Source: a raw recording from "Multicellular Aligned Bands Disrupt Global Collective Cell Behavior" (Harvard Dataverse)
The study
The authors confine primary pig aortic valve interstitial cells to circular collagen islands printed on soft (~20 kPa) polyacrylamide gels and study how the cells organise and behave collectively over days in culture. Cell type is inferred from the paper; the files are unlabelled.

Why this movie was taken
It is one of several islands imaged daily with calcium depleted by 1 mM EDTA, added 24 or 48 h after seeding. This island is in the 24 h group; addition is inferred to come just after frame 1, and EDTA stays to the end. Group is read from the authors' slides, dose from the paper. Grey is 20x phase contrast; there is no fluorescent marker. The island is nominally 400 µm across; 0.70 µm per pixel, field 694 µm. Four frames at one stage position: culture day 1 (0.0 h, about 24 h after seeding), day 2 (23.9 h), day 3 (47.1 h), day 4 (70.8 h). Images were binned 2x2, background-evened and given one fixed contrast, but not registered. Single cells cannot be followed between frames, and focus, optical contrast and position vary.

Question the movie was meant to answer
What, if anything, happens to the shape, arrangement and number of cells on a confined island when calcium is depleted from 24 h after seeding?

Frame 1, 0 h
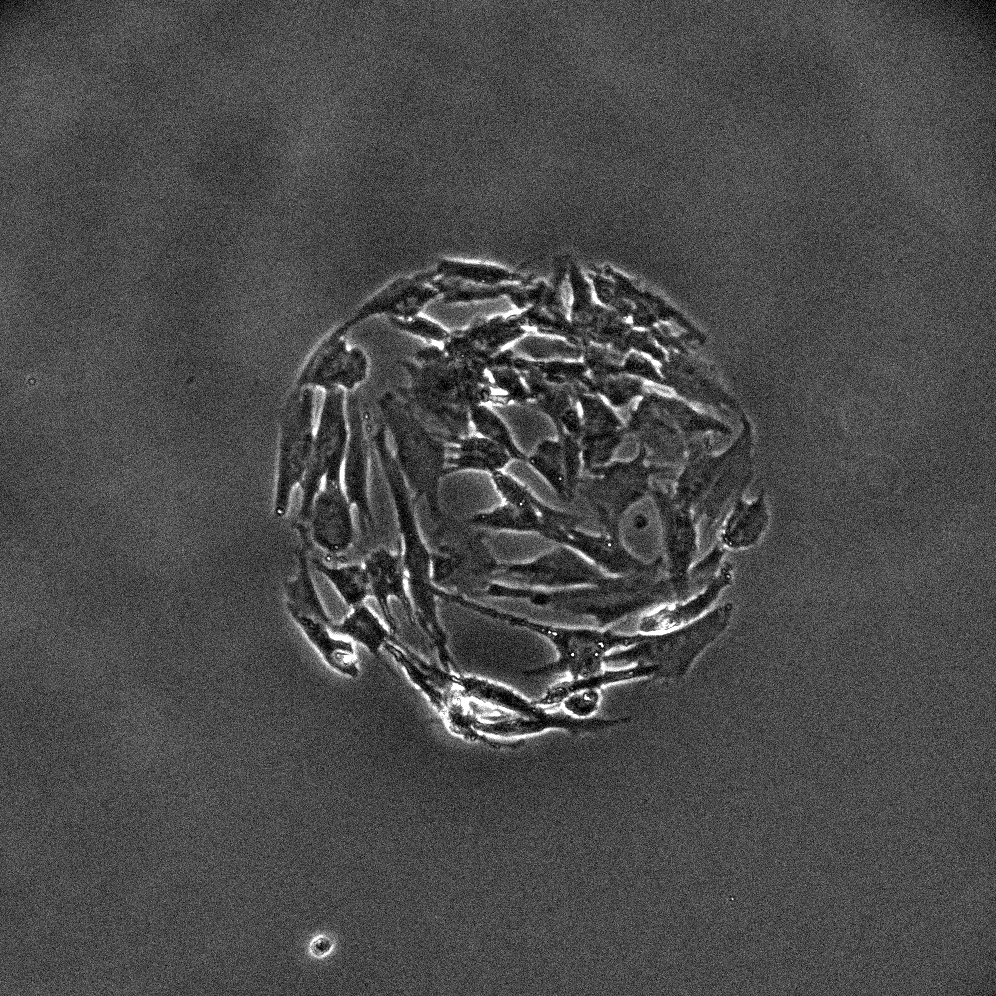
Valve interstitial cells are the fibroblast-like cells that maintain the aortic valve's collagen matrix. Here they grip a collagen disc through integrins and pull on the soft gel with actomyosin. Bare polyacrylamide gives them almost nothing to hold, so the colony stops at a circular border about 350 µm across. Neighbours can also pull on each other through cadherins, whose extracellular domains need calcium to stay rigid and bind. EDTA should therefore test how far the collective depends on cell-cell adhesion. It may be a partial test: if the medium holds the usual 1.8 mM or so of calcium, 1 mM would remove only part of it. EDTA also binds magnesium, which integrins use, but far more weakly than calcium, so with calcium in excess most of the magnesium should be spared.

This is the baseline, inferred to precede EDTA. The cells have attached and spread into spindles and polygons, but they have not closed into a sheet: rounded, smooth-edged patches of substrate remain between them, spanned by taut processes that suggest tension, and the lower-left border is notched where no cell has reached the edge. Cells are crowded in the upper part of the island and sparser below. Many rim cells bend along the boundary, while interior cells point in mixed directions, so confinement probably already guides the edge without ordering the centre. A few compact, bright cells at the lower rim may be poorly spread, dividing or detaching.

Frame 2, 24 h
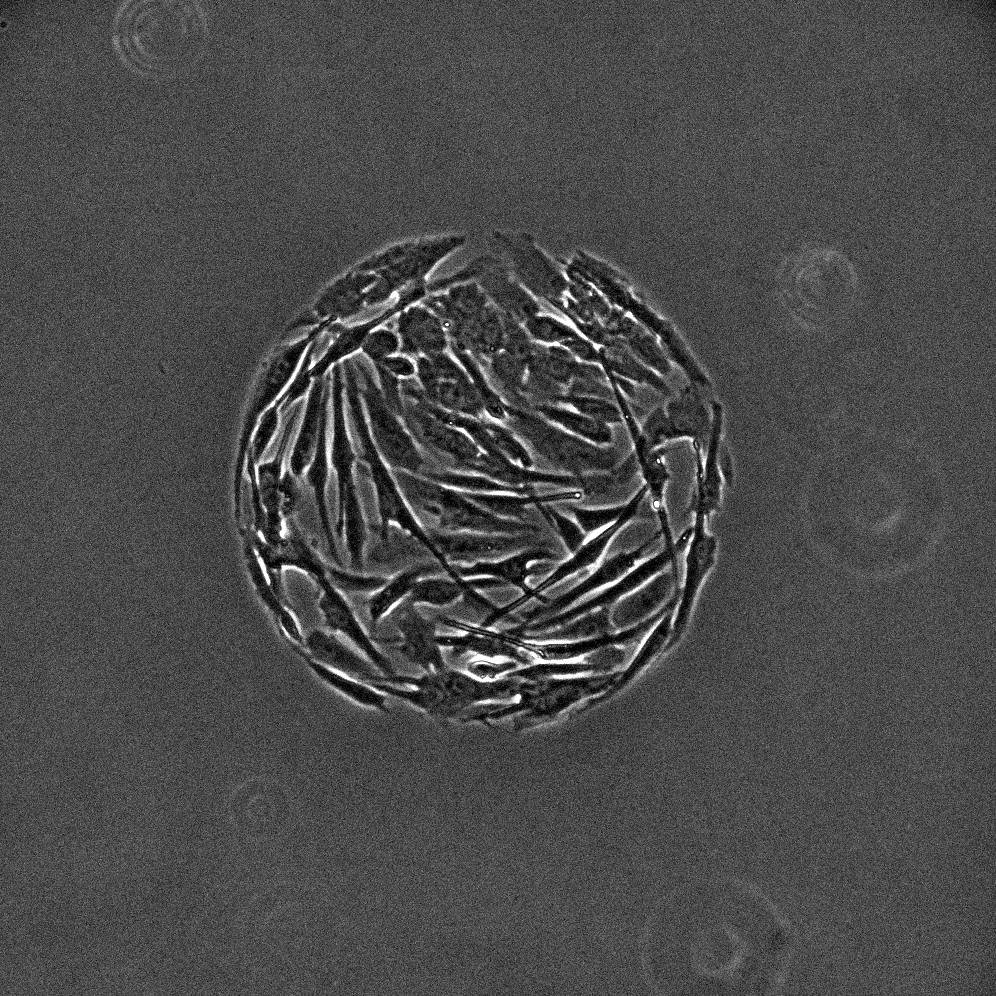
After roughly a day in EDTA, if the inferred timing is right, the cells have neither detached nor rounded up en masse. They have spread across the disc and lengthened into slender spindles. Enough integrin grip on collagen evidently survives for them to spread and polarise. The large bare patch near the lower rim is occupied and the border is almost a full circle of cells bent along it, broken mainly by a small gap at the top. Most remaining spaces are slits between neighbours, though a few rounded openings persist inside the right and lower-left rim.

The edge is now strongly ordered: on a scale where 1 means every cell lies along the boundary, rim alignment has risen from about 0.7 to 0.9. Inside, order is local: spindles fan down the left side, lie across the middle and run obliquely toward the lower-right rim, while the upper region keeps broader, flatter cells. Such domains can arise from crowding and steric alignment, without strong cadherin junctions. Confined rat fibroblasts given the calcium chelator EGTA also lie along a circular boundary (PMC8478414). Several long processes cross other cells, perhaps because contacts are weak, though fibroblasts often overlap anyway.

Migration, spreading or division could have filled the gaps; cell number is uncertain. Elongation and filling do not need calcium depletion: two sibling islands not yet due EDTA at this culture age are also packed with elongated, partly aligned cells.

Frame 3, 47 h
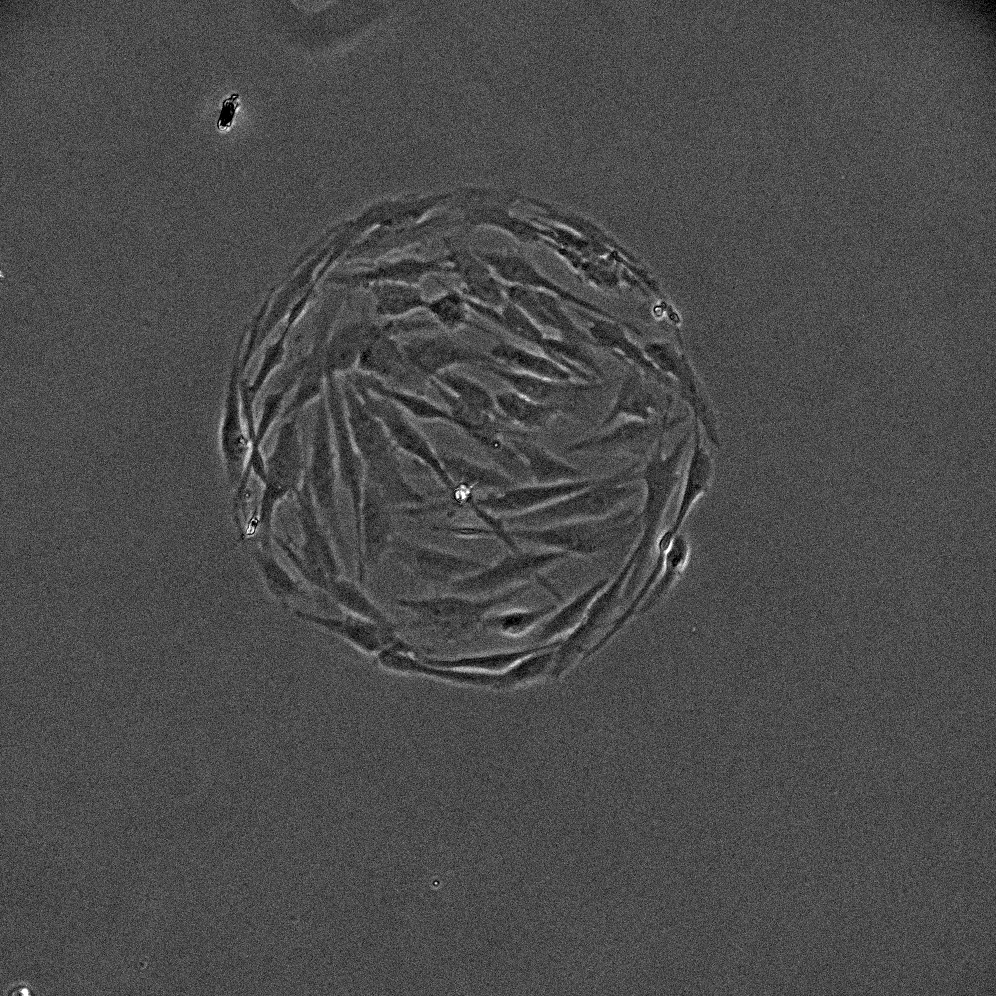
The colony holds its footprint through a second day of presumed EDTA exposure, but it has begun to loosen inside. Its outline is still about 350 µm across, with no retraction or mass rounding, so the cells' grip on collagen still balances their own pulling. Inside the upper-right rim, where cells lay packed at 24 h, a halo-edged bare channel now runs between them, and pale lanes separate many of the central spindles. The lower-left rim keeps an opening, while the one near the right rim is partly bridged by flat cells. Weaker phase contrast hides thin cell margins, so the total bare area is uncertain; fewer distinct cell bodies stand out than at 24 h, which hints at early loss without proving it. Two sibling islands in the same treatment group also show gaps by this age.

Order has spread inward rather than sharpening at the edge. Rim cells were already nearly all bent along the boundary at 24 h and remain so, in nested arcs. In the upper region, many of the broad cells have given way to oblique spindles that roughly follow the nearby border. The left-hand fan and the transverse spindles in the middle persist as domains. Cells meeting at different angles probably lock these in by crowding, and the boundary biases its neighbours inward, which need not require strong cadherin junctions.

A few compact bright bodies could be dying or dividing cells, or debris.

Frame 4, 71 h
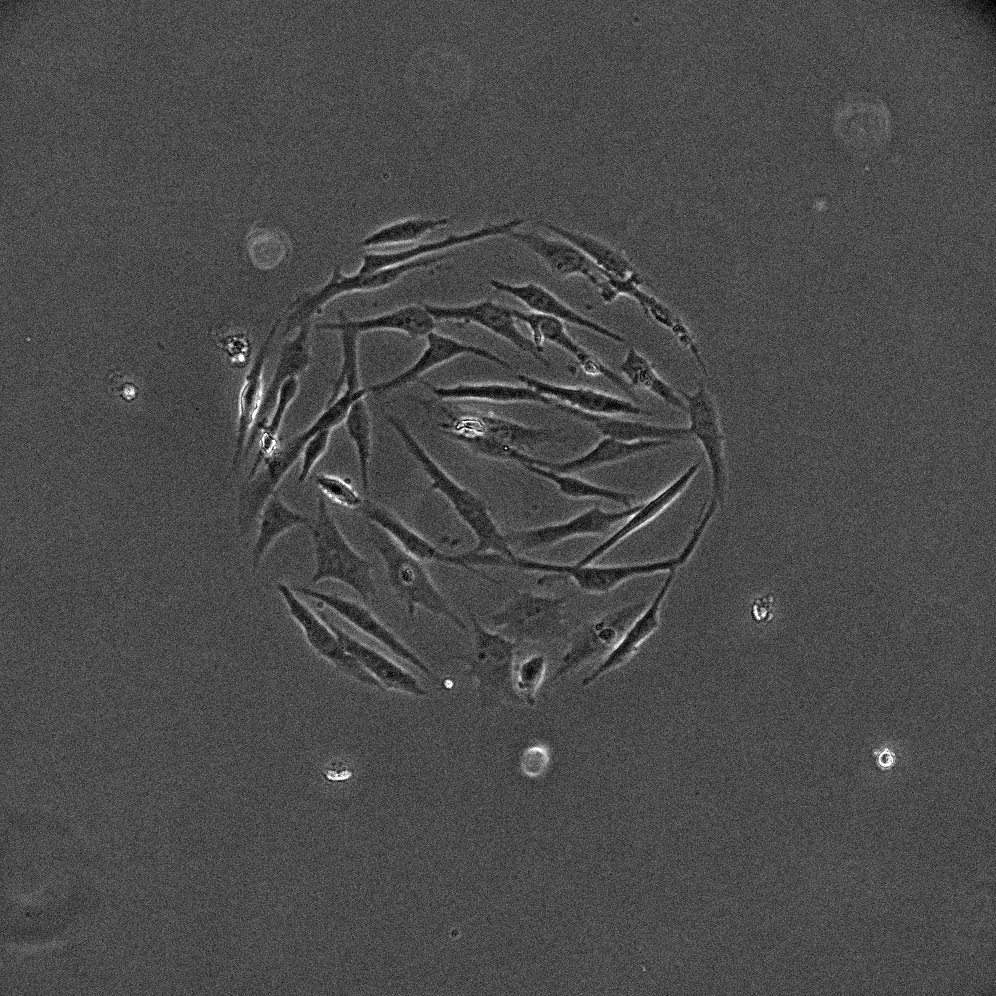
The colony is now coming apart into separate cells: where spindles lay side by side at 47 h, wide bare substrate separates them. Cell-free ground within the disc has at least doubled at similar image contrast. Attached cells fall from roughly 70 to roughly 50, an approximate count because overlapping cells are hard to separate. Refractile or rounded bodies lie outside the island, several out of focus and probably floating. Some are likely detached or dying cells, though they could have drifted from elsewhere.

Neuronal-type cadherin contacts begin to come apart promptly when calcium is chelated strongly (PMC3847041), so this late loss suggests slower failure: weakened integrin grip, lost survival signalling or cumulative toxicity. Two sibling islands in the same group thin out similarly, whereas two islands given EDTA a day later still look densely covered at this age. Culture age alone is therefore a weaker explanation, although those islands are larger and come from other sample series.

Most survivors still grip collagen as taut spindles, often touching only at their tips, but several near the lower rim are broad and flat. They keep roughly the same circular footprint, with breaks along the lower rim. Rim alignment has slackened and the left-hand fan has largely broken up, while upper and right rim arcs and transverse spindles persist, so crowding, which I earlier suggested locks domains in, is not needed to maintain all the alignment.

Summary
Valve interstitial cells grip the printed collagen through integrins and pull with actomyosin, while the non-adhesive gel around them fixes the colony's outline. At 0 h, inferred to precede EDTA, the cells were a mix of spindles and polygons, with bare patches between them and mixed directions inside. By 24 h they covered most of the disc, many had lengthened, and the rim was already strongly aligned along the boundary, with local domains within. At 47 h the footprint and rim order held, alignment had spread into the upper interior, and the first bare channels and lanes had opened between cells. Crowding and boundary guidance can explain this order without strong cadherin junctions.

At 71 h the colony had opened into separate, mostly narrow cells with wide bare gaps. Attached cells had fallen from roughly 70 to roughly 50, and rounded bodies lay outside. The survivors still marked roughly the original circle, though broken along the lower rim, and kept part of their alignment; the left-hand fan was largely lost. Collective cover therefore failed late, after local loosening, without the colony pulling inward into a clump.

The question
Partly answered. During presumed EDTA exposure, cells became slender and aligned along the rim (by 24 h), then the upper interior aligned (47 h). They loosened locally (47 h), then separated and became fewer (71 h). Early calcium depletion did not cause prompt rounding or detachment, and neither spreading nor rim alignment was prevented. Elongation and filling are not specific to EDTA, because two sibling islands not yet due EDTA at 24 h do the same. The late thinning is the strongest change: it recurs in two other islands of this group, whereas two islands given EDTA a day later look densely covered at the same age. That favours longer depletion as a cause, but those islands are larger and come from other sample series, no never-treated island was compared, and addition times are inferred. Whether cells died, detached or left cannot be read from daily unlabelled frames.

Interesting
1. The island thins in place at 71 h, while one island of the 48 h group tears from its edge and pulls into a clump, starting before its inferred EDTA addition. In rat fibroblasts, condensation needs both contractility and cell-cell adhesion, and EGTA weakened the adhesion without changing traction (PMC8478414). Early EDTA may have uncoupled these cells before they could pull together. This is a guess, because two other islands of the 48 h group did not clump. Measure traction and stain N-cadherin and cadherin-11 in both groups.

2. Several survivors meet tip to tip at 71 h, notably along the right rim, after side-by-side neighbours have parted. Residual junctions might persist at tips, or the cells may simply overlap. Confidence is low. Cut single contacts by laser to look for recoil.

3. Cells at the upper-right rim look granular at 47 h, and a beaded strand lies there at 71 h. Rough texture was already present there at 24 h, and perhaps at 0 h, so it need not be caused by EDTA. This could be local degeneration or debris caught on the cells. The texture is moderately clear, its meaning uncertain. Hourly imaging with annexin V and a membrane-impermeant dye would distinguish them.

